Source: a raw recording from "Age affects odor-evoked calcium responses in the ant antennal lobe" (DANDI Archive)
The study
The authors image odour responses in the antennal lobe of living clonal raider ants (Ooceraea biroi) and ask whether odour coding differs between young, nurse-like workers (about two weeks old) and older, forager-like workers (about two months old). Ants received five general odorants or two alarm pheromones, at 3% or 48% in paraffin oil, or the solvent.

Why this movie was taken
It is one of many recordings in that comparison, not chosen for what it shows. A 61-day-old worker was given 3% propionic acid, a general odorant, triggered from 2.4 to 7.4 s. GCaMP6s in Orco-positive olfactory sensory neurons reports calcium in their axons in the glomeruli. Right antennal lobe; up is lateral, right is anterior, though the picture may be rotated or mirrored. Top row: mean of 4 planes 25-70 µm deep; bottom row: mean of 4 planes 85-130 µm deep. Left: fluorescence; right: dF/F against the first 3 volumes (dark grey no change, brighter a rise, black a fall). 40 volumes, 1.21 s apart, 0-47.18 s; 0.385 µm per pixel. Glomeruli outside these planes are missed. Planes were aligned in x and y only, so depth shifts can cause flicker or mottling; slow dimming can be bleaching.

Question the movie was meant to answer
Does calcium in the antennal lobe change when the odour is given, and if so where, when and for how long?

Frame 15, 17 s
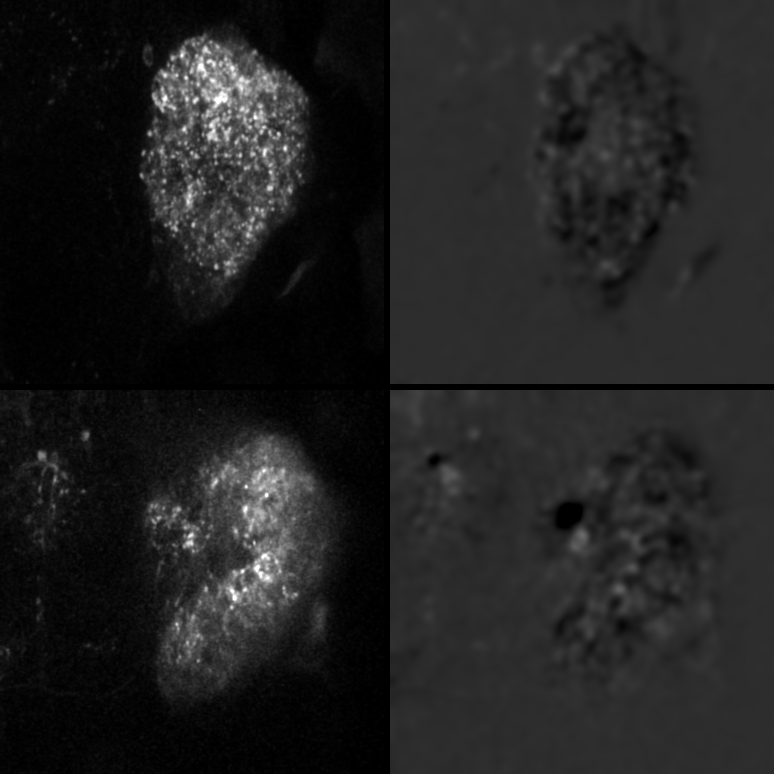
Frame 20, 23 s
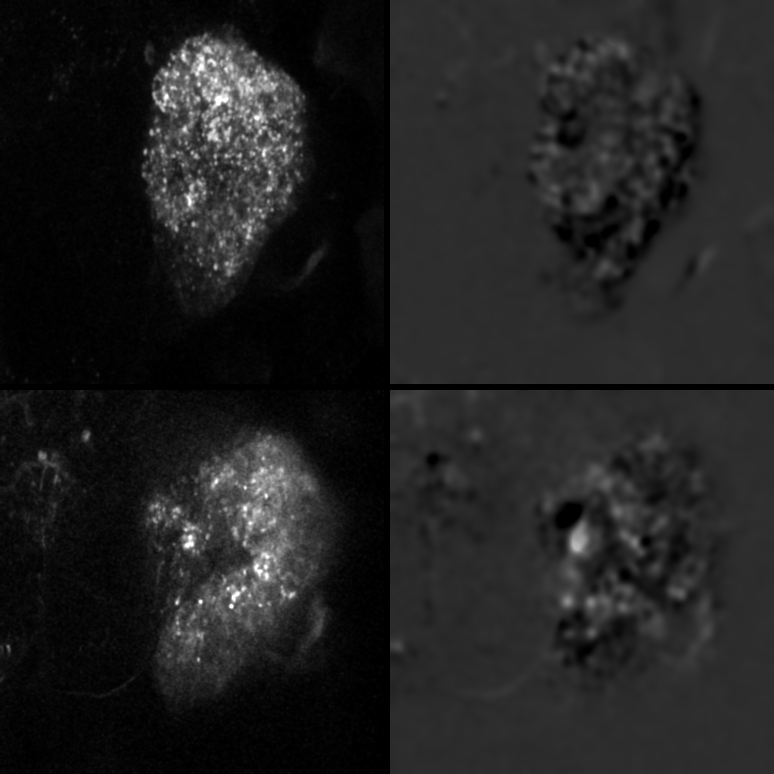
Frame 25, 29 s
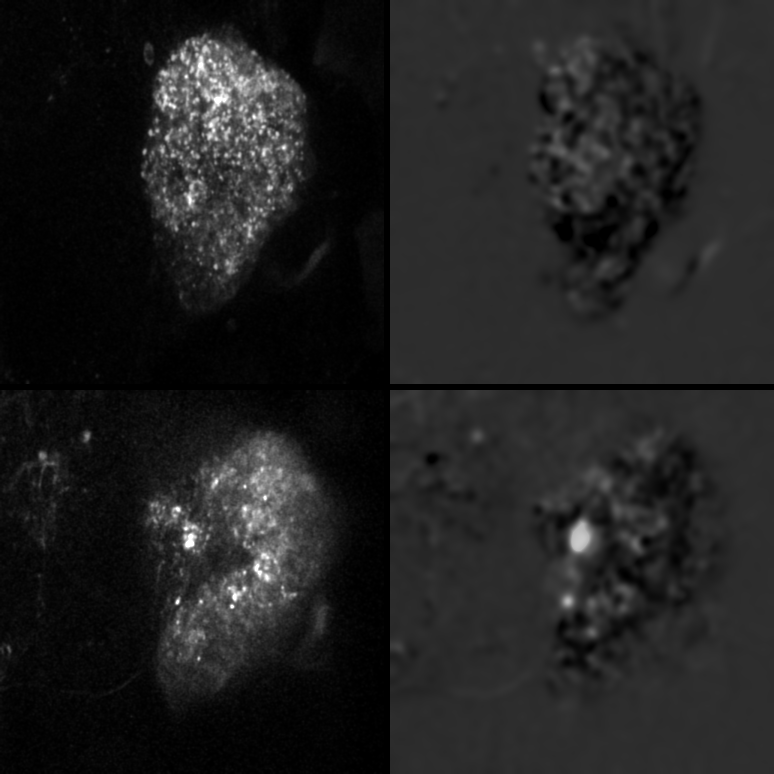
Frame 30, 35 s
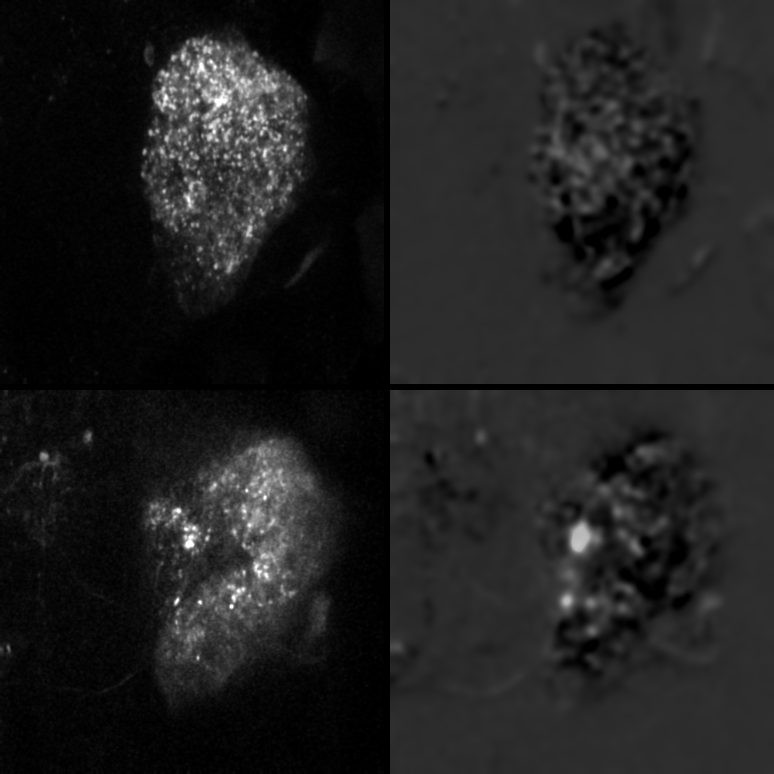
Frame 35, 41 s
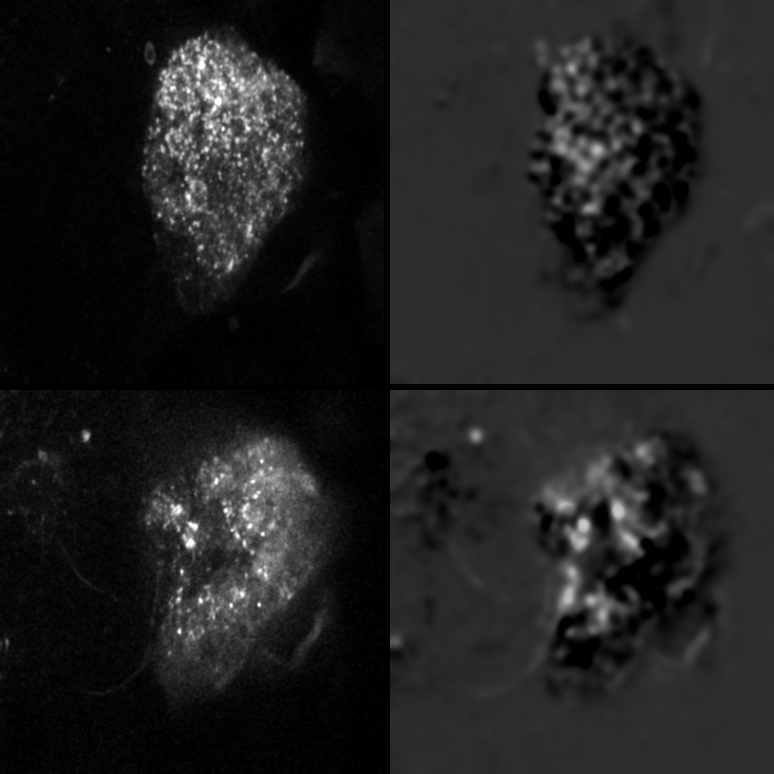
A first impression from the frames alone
One unit in the axon cluster rises late and stays high, long after the odour. Seen: one group of terminals begins to brighten at 15-16 s, about 8 s after odour offset. It grows into a compact oval, peaks at 30-31 s at about twice baseline, and is still about 80% up at 40 s. It keeps its outline while the band margin darkens and clears several times. The background gives no reason for a rise that starts this late and lasts this long. Established: GCaMP6s normally decays within seconds once calcium entry stops. Inference: the terminals probably receive continued firing, lose presynaptic inhibition, or burst spontaneously. The earlier note that this unit rose during the odour in another recording of the same ant makes variable latency possible. Slow depth drift may add to the size of the rise.

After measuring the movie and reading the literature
One smell-nerve unit switches on late, stays bright
In one of two recordings of one ant smelling propionic acid, a small group of nerve endings nearly doubled in brightness starting about 8 seconds after the odour ended and stayed bright for half a minute; in the other it rose around odour onset, so its timing varies, but whether the odour causes the rise is untested.

What is missing comes first. There was no solvent or no-odour trial, no single raw plane, no calcium-insensitive reference and no record of odour at the antenna. The cause of this rise is therefore untested.

What is seen: in a 61-day-old worker, one compact group of beads beside the deep curved band hardly changes during propionic acid. From 15.7 s, about 8 s after the odour, it brightens, reaches 1.9 times baseline at 30 s and is at 1.7 times at 40 s. After that the bead pattern changes and the decline is not a clean measure.

Could the data processing produce this? Each deep picture averages four planes aligned only sideways, so a structure entering focus could mimic a rise. Drift is plain: a spot elsewhere rises about 2.6-fold, and the surroundings were moving toward their late appearance before onset. Yet when late frames are compared with early frames that look alike, the unit's excess is 1.87 and 0 of 101 other patches come near (next 1.26). Pairs that match near the unit also match in the distant band, and the same beads brighten in place. I infer a calcium rise, probably enlarged by drift.

Is it tied to the odour? In this ant the unit rises in 2 of 2 propionic acid trials, late in one and around odour onset in the other, and not in the 1 isopropanol trial, where it falls more than any of 93 other patches (0.74). The first pattern favours an odour response of variable delay. The shift in onset and the isopropanol fall favour activity not locked to the odour. In the second propionic acid trial the rise begins at the nominal trigger and steps up most during the odour, so it does not show a pre-odour start. I hold the two nearly equal, 46% for unlocked activity and 43% for an odour response.

Other animals add little. One of three other ants shows a late rise at 20-23 s in a similar cluster, but its early frames flicker in depth and homology is unproven. The other two show no rise. I make no claim beyond this ant.

The source paper does not report this in the passages read; its frame 9-14 peak maps would nearly miss it, while its check for constant baseline speaks somewhat against spontaneous activity. The nearest paper opened describes prolonged and off responses in fly sensory axons. What remains new is small: one adult ant unit, a half-minute duration, and an onset that differs between two trials.

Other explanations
1. Odour-evoked, variable latency, sustained after-response (about 43%). For: rise in 2 of 2 propionic acid trials and 0 of 1 isopropanol trials in this ant; bump of 1.06-1.13 at frames 7-9; prolonged and off responses exist in fly sensory axons. Against: roughly 10 s spread in onset for the same ant and odour; decline with isopropanol suggests the unit also changes without this odour. Late odour delivery is a sub-case that cannot be tested.

2. Depth drift alone (about 8%). For: clear drift; texture moves toward the late state before onset; plane averaging could hide a structure entering focus. Against: 0 of 101 patches comparable, matched pairs, beads brightening in place, and the same unit rising at well-matched texture in rec_16034758. Drift probably adds to the size.

3. Bleaching, saturation, display scaling or excerpting (under 2%): wrong sign, few clipped pixels, result holds in linearised fluorescence, all 40 volumes present.

Continued firing, lost presynaptic inhibition and bursting cannot be told apart; calcium overload in stressed terminals is also untested.

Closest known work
Nearest opened: PMC5960692 (passages read). Fly sensory axons show on, off and prolonged calcium responses; most positive responses return to baseline within a 20 s recording; propionic acid inhibits some glomeruli, sometimes followed by off responses. Left as new: an ant, about 30 s duration, and onset that shifts between two trials of one animal.

PMC11265976 (opened): same dataset; slower decline of 3-hexanone response in PGb of old ants. Evoked, identified glomerulus, no late onset.

PMC13733831 (opened, abstract only): spontaneous calcium events in sensory neurons of the same species with GCaMP6s, slower by mid-metamorphosis. Pupae; the late mode is synchronous in both antennae; here an adult and one unit.

PMC4735300 (opened): fly receptor neuron firing for minutes after a 0.5 s pulse; starts at the pulse. It cites Montague 2011 'supersustained' responses (not opened).

PMC10334690: tried, not in the open collection. PMC13066794: search abstract only.

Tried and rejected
- Drift as whole cause: rejected by texture-matched pairs and the whole-lobe scan; not rejected as a contributor.
- Fast depth wobble: texture jumps change the unit by only about 4-6%; weak test, as wobble may not sample the drift direction.
- Matching depth across recordings: best local correlation only about 0.7; not used.
- A bead below the cluster as a co-active axon: rejected, since an unrelated spot rises equally.
- rec_16047793 as a clean repeat: downgraded. Matched excess 1.59, next of 50 patches 1.05, but frames 2 and 6 flicker and early frames mispredict each other by 0.79-1.33.
- rec_16038421 as a unit always on: dropped; bright cluster 0.85-1.0 for most sampled frames, then down to 0.56 at its lowest.
- Pre-odour start in rec_16034758: not claimed.
- A check returned nothing and was rerun faster as a check.

